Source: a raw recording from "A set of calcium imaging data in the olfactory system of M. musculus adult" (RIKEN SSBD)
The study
In vivo two-photon GCaMP imaging at several levels of the adult mouse olfactory system, comparing activity during nasal airflow and during odors at several dilutions.

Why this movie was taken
It is one trial of a concentration series that also includes butyric acid, other dilutions and a blank. The mouse is tracheotomized, with artificial sniffing (one cycle per 0.6 s, inferred). GCaMP3 (brighter when calcium rises) reports mitral/tufted cells of the olfactory bulb, inferred to be their dendrites in glomeruli. The odor, from the file label, is 'Hex' (hexanoic acid or hexanal) at 1:8100. Stimulus times are not recorded; an onset near 55 s is only inferred from other sampled trials, and the offset is unknown. Both panels show the same 509 x 24 µm strip, 0.66 µm per pixel. Top: fluorescence in gray. Bottom: dF/F against the mean of 48-53 s: black no change, red +30%, yellow +80%, white +150% or more, blue -25%, cyan -50%. There are 207 frames, 0.106 s apart, each the mean of 3 scans, from 48.0 to 69.8 s of a 73 s recording. There is no motion or bleaching correction, so drift or fading can appear as dF/F change. No structures are labelled.

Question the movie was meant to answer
Does calcium in these mitral/tufted processes change during the trial, and if so where, when and in which direction?

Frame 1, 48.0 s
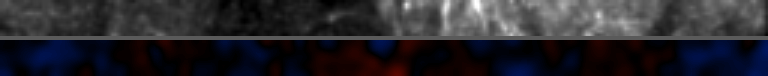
Mitral and tufted cells are the output neurons of the olfactory bulb. Each typically sends one apical dendrite into a single glomerulus, where it branches into a tuft and receives glutamate from the axons of sensory neurons that share one odorant receptor. Depolarization and spiking open calcium channels in the tuft, so GCaMP3 brightens, while periglomerular and other inhibitory interneurons can hold the same dendrites down. Airflow matters too: in other work, many sensory neurons respond to the pressure of air as well as to odor, giving the tufts a sniff-locked rhythm. Here artificial sniffing fixes that drive, and the trial asks whether dilute "Hex" adds to it, suppresses it or leaves it unchanged.

At this point, before the inferred odor onset, the processes appear to be in their resting, airflow-driven state. The brightest stretch, right of the strip's middle, holds streaky processes that are probably tuft dendrites of one or more glomeruli; the dimmer neighboring stretch may be a gap between glomeruli or weakly labelled tissue. Resting brightness reflects GCaMP3 amount as well as calcium, so it does not rank activity. Changes are weak, patchy and of both signs, the clearest rise lying largely in dim tissue where noise inflates dF/F. No glomerulus-wide response is evident.

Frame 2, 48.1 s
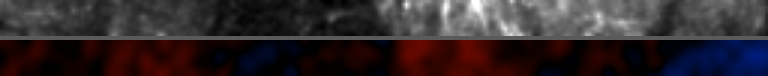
The mitral/tufted processes are probably still in their airflow-driven resting state, well before the inferred odor onset. Calcium signal is now about 5-10% above baseline across the left part of the bright stretch, where it had been near or below baseline one frame ago. Weaker rises appear in the processes toward the left end, while the right end dips further below baseline.

A rise this fast is possible for GCaMP3, and neighboring glomeruli can follow airflow at different phases of the 0.6 s cycle, so these patches could be part of a sniff-locked rhythm. One step covers only about a sixth of a cycle, however, and slight tissue movement or noise could do the same. The dim tissue keeps a faint rise of about 2%, little changed from 48.0 s; so little signal comes from there that it cannot be told from noise. Neither the new rise nor the dip can yet be called a response.

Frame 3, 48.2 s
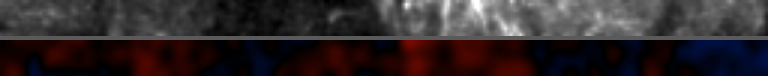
The mitral/tufted processes are probably still following airflow alone, with no event that stands out from frame-to-frame flicker. The bright, streaky tufts stay about 6% above baseline for a second frame. That persistence is what GCaMP3's decay over a few hundred milliseconds would give after a small calcium rise, but slow movement or a slight baseline offset would also last this long.

At the strip's end beyond those tufts, the dip has eased about halfway toward baseline within 0.1 s. Released inhibition or the next airflow phase could lift calcium there, yet so brief a dip is equally well explained by noise or tissue shift. The dim neighboring tissue still shows its weak rise, now about 3%, in step with the tufts beside it; out-of-focus light from them or sparse dendrites of its own could both give that. Whether any patch is sniff-locked depends on its returning about every 0.6 s, which three frames cannot show.

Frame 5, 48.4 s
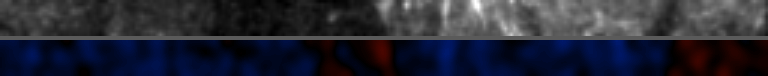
The mitral/tufted processes lose a little calcium signal together, probably as part of the pre-odor airflow background. The signal first falls about 4% below baseline in the processes beyond the bright streaks, then, 0.1 s later, by about 5% across most of the strip, streaky tufts and left-hand processes included. If neural, this could be the waning phase of a sniff-locked rise, with excitation fading and interneuron inhibition possibly helping.

The farthest processes, across a narrow dark gap, go the other way, from below baseline to about 3% above. They could belong to another glomerulus at a different airflow phase. Sideways movement is an unlikely rival, since the streaks hold their place to within about 0.2 µm; a shift in depth is harder to exclude, because the curved process in the dim tissue loses part of its arc and a weak rise clings to the edge of the bright stretch. Less than one cycle has been seen, so a rhythm remains unproven.

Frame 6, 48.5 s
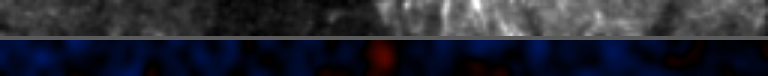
The mitral/tufted processes drift back toward their airflow-driven baseline, with no sign of a response. The shallow calcium dip seen 0.1 s ago weakens across much of the strip and breaks into patches in the streaky tufts, where one small spot now reads barely above baseline. If the dip was the waning phase of a sniff, renewed sensory input or easing inhibition could be starting to lift it, but noise would look the same.

The processes beyond the dark gap slip from about 3% above baseline to just below it as the tufts climb, so they still move against the tufts, as a separate glomerulus at another airflow phase would. Steps this small are close to noise, and one reversal settles nothing. The rise at the edge of the bright stretch stays compact and confined to that border, as expected if the tissue is slightly displaced in depth, though a single active process there is not excluded. A sniff-locked rhythm would predict that the tufts' rise of 48.1-48.2 s returns near 48.7-48.8 s.

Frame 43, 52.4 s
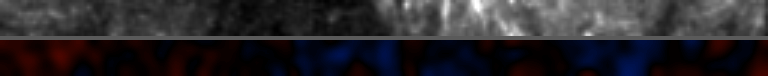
The mitral/tufted processes are still in their airflow-driven resting state, and that state is now clearly rhythmic. From 48.5 to 52.4 s calcium signal in the streaky tufts rises and falls by roughly 7% about once every 0.6 s, the artificial sniff period. Each rise comes about 0.05 s earlier in the processes beyond them, which swing less, and about 0.05-0.1 s later in the left region and left-end processes. The farthest processes run nearly opposite, high at 51.9-52.0 s while the tufts are low and slightly low by 52.2-52.3 s.

One sniff stands out: at 49.8-50.0 s the tufts reach about 11% and the adjoining processes 16% above baseline together, fading within 0.3 s, as if one breath of air or a burst of common input drove both harder. No sustained shift follows.

Sensory drive and interneuron inhibition could set the regional delays. The streaks move sideways by only hundredths of a micrometer at the sniff rate, too little to make these swings, though rhythmic movement in depth remains possible. The compact edge rise has gone, so it was transient.

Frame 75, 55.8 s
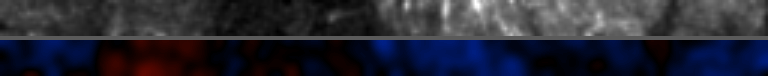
Most of the mitral/tufted processes now spend the sniff cycle below their earlier calcium level, while the left region still rises above it. The tufts' sniff-timed peaks shrink from about 7% at 53.0 and 53.5 s to baseline from 54.1 s on, and their troughs deepen to 12-14% below it by 54.5-55.0 s. The adjoining processes drop about 10% from 55.0 to 55.7 s and are almost back by 55.8 s. The processes past the dark gap keep their opposite rhythm until about 55.1 s, then sink below baseline and lose it. The left region peaks every 0.6 s, at 54.8, 55.4 and again from 55.8 s, which fits sniff-locked drive to a separate glomerulus.

Interneurons recruited by other glomeruli, or weaker sensory input, may be starting to suppress airflow-driven firing. The tufts' decline begins about a second before the inferred odor onset, however, so its start cannot be credited to odor with confidence. Uniform bleaching would not spare the left region; a depth shift could. The curved process in the dim tissue flares at 54.2-54.9 s and then fades, so it probably has a brief calcium event of its own.

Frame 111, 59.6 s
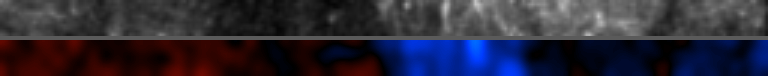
The mitral/tufted dendrites in the streaky tufts are now held in a sustained suppressed state, the clearest change so far and consistent with odor-evoked suppression. It has built up slowly, from about 8% below baseline averaged over the sniff near 56.5 s to about 18% near 59.5 s, with the brightest streaks about a third down. The sniff rhythm survives at roughly half its earlier size, easing the drop to 12-14% at 58.9 and 59.5 s. Interneurons driven by other glomeruli could hold these cells down, or sensory axons could release less glutamate. In other work, suppressed mitral/tufted calcium nearly always came with suppressed glutamate input [PMC8059884].

The drop ends sharply at the adjoining processes, which hover near baseline, but the processes past the dark gap also stay 4-8% low with little rhythm, so suppression skips one region. The left-end processes have risen above baseline since about 57 s, reaching 16% at 58.4 and 59.0 s in sniff-timed steps, and the left region peaks with them at 59.0 s and again near 59.5 s. The left region rises as much in the blank trial, so its share need not be odor. Opposite signs exclude uniform bleaching, and the streaks keep their positions; a tilt in focus remains possible.

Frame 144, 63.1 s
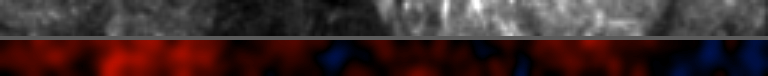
The mitral/tufted dendrites in the streaky tufts escape the steady suppression and swing strongly with the sniff again. They are lowest at 60.9-61.0 s, about 22% below baseline, lift almost to baseline at 61.9 and 62.5 s, fall back between, and rise slightly above it by 63.1 s. Interneuron inhibition may be weakening, or sensory drive returning as the odor ends; butyric acid responses in the same series collapse between about 61.4 and 62 s, so odor probably leaves then.

The adjoining processes go from near baseline to three sniff-timed rises of about 19, 27 and 31% at 61.3, 61.9 and 62.5 s, then fade to 8% at 63.0 s. The first comes while the tufts are still suppressed, so release of the tufts does not set it off. The left-end processes peak with it, at 24%. The blank trial shows rises of only 9-12% at this time. Rebound from inhibition or an odor-off burst could explain the excess; inhibition can evoke rebound in tufted cells [PMC8127944]. A flow change at the valve could add a little.

The left region peaks every sniff at 14-17% from 62.0 s, and the processes past the dark gap stay low. Such opposite changes across a sharp border support separate glomeruli, though rhythmic focus shifts could contribute.

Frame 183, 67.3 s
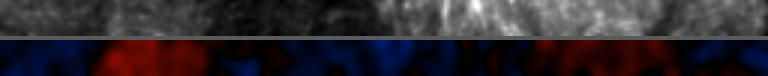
Most mitral/tufted processes have settled back into a sniff-timed rhythm, as if odor drive has faded or adapted. The streaky tufts first recover fully, swinging up to 6-7% above baseline at 63.7 and 64.3 s, then slip from about 65 s. By 66.9-67.0 s their troughs reach about 12% below baseline and their peak at 67.3 s falls just short of it. Lingering or renewed inhibition, bleaching or drift could each pull them down again.

The adjoining processes rise by 14% at 63.7 s and 6% at 64.2 s, then join the rhythm near baseline, so their excess activity was transient. The left region peaks at 18% at 63.8 s and keeps returning every 0.6 s, at 66.7 and 67.3 s by about 10%, supporting airflow-locked input. The left-end processes are now mostly low.

The processes past the dark gap climb back to baseline by about 63.3 s and again run opposite, high at 66.3 s while the tufts fall and fading as they recover. Their loss of opposition at 55.8 s was therefore temporary, which favors a separate glomerulus at another airflow phase, although sniff-locked movement in depth could mimic this.

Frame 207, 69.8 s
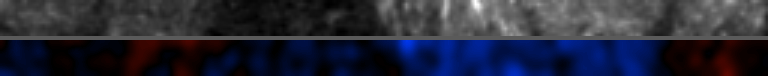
The mitral/tufted dendrites in the streaky tufts end the record below baseline through whole sniff cycles, so their return to baseline at 63-65 s did not last. Their calcium signal swings between about 5 and 15% below baseline, with a trough near 13% at 69.4-69.5 s that eases only partly by 69.6-69.7 s. The adjoining processes, still reaching baseline at 68.9 s, stay low through the last cycle too. Lingering or renewed interneuron inhibition, or weaker sensory input, could do this, but bleaching or drift over 20 s could also contribute; the blank trial's tufts dip near 68.5 s as well.

Sniff timing persists elsewhere. The left region rises at 69.6-69.7 s, less than at 67.3 s, as the processes past the dark gap fade from their 69.3-69.4 s high; those rise again by 69.8 s as the left region wanes.

Calcium therefore changes in both directions by place and sniff phase. The blank trial shows the same rhythm but no sustained tuft suppression between 55 and 62 s, which makes odor the likelier cause of that drop, though one trial of each is thin evidence.

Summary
Mitral and tufted cells receive sensory input in glomeruli, and interneurons there can suppress them. Artificial sniffing drives this circuit rhythmically even without odor. From 48 to about 54 s, calcium in the streaky tufts swings by roughly 7% every 0.6 s. Other regions follow at fixed delays, and the processes past the dark gap run almost opposite. The blank trial shows the same order of phases, so sniff-locking is well supported.

The tufts begin to decline near 54 s and sink slowly to about 20% below baseline at 58-61 s, about a third in the brightest streaks, with the rhythm halved but not abolished. The processes past the dark gap sink 4-8% and nearly lose their rhythm. From 61.3 s the left-end processes jump 24% and the adjoining processes give three sniff-timed rises, up to 31% at 62.5 s. The first comes before the tufts are released at 61.8-63.1 s. All then return to rhythm near baseline, and after 65 s the tufts decline again, more shallowly. Interneuron inhibition or reduced sensory drive probably causes the main suppression.

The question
Mostly answered. Calcium does change. The streaky tufts are reversibly suppressed, deepest at 58-61 s (59.6 s). The adjoining processes rise at 61.3-62.6 s and the left-end processes at 57-62 s. Faster changes of both signs follow every sniff (52.4, 67.3 s). Recovery at 63-65 s argues against bleaching as the cause of the main drop, opposite signs argue against a uniform artifact, and the streaks move sideways by no more than about 0.4 µm. A reversible depth shift remains possible.

Odor is the likely cause. The blank trial has no sustained tuft drop at 55-62 s and only 9-12% rises in the adjoining processes near 62-63 s, whereas "Hex" at 1:900 repeats both the drop, more weakly, and the late rises, to 32%. Butyric acid instead excites the same tufts strongly, from 55.2-55.3 s to about 61.5-62 s. The tufts' decline starts before that onset, so its beginning is uncertain. The left region's rise at 58-64 s also occurs in the blank and cannot be credited to odor. Each condition was compared in a single trial, and stimulus times are unrecorded.

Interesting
1. Suppression lowers the tufts for several seconds, then releases within one to two seconds near the probable odor end. Lateral inhibition or less sensory glutamate could do this. In other work, suppressed calcium nearly always came with suppressed glutamate [PMC8059884], and blocking presynaptic GABA-B receptors left suppression intact [PMC8578712]. The time course is fairly certain, the mechanism is not. Test with recorded valve times, repeats, and glutamate and calcium imaging in the same glomerulus.

2. The processes past the dark gap run opposite to the tufts (48.4, 52.4, 69.8 s), also in the blank, but lose this rhythm from about 55.2 to 63 s here and not in the blank. Neighboring glomeruli may follow airflow at different phases. Confidence is fairly high for the rhythm and moderate for its neural origin. Test with a calcium-insensitive red marker to track depth, and by stopping the airflow.

3. The adjoining processes rise from 61.3 s, while the tufts beside them are still suppressed, and so near the probable odor end that an odor-off or rebound burst in a separate glomerulus is plausible. Both "Hex" dilutions show it. Confidence is moderate for the event and low for the mechanism, since the blank's smaller rises suggest that valve flow may contribute. Test with varied odor duration, repeated blanks and simultaneous imaging of sensory axon terminals.

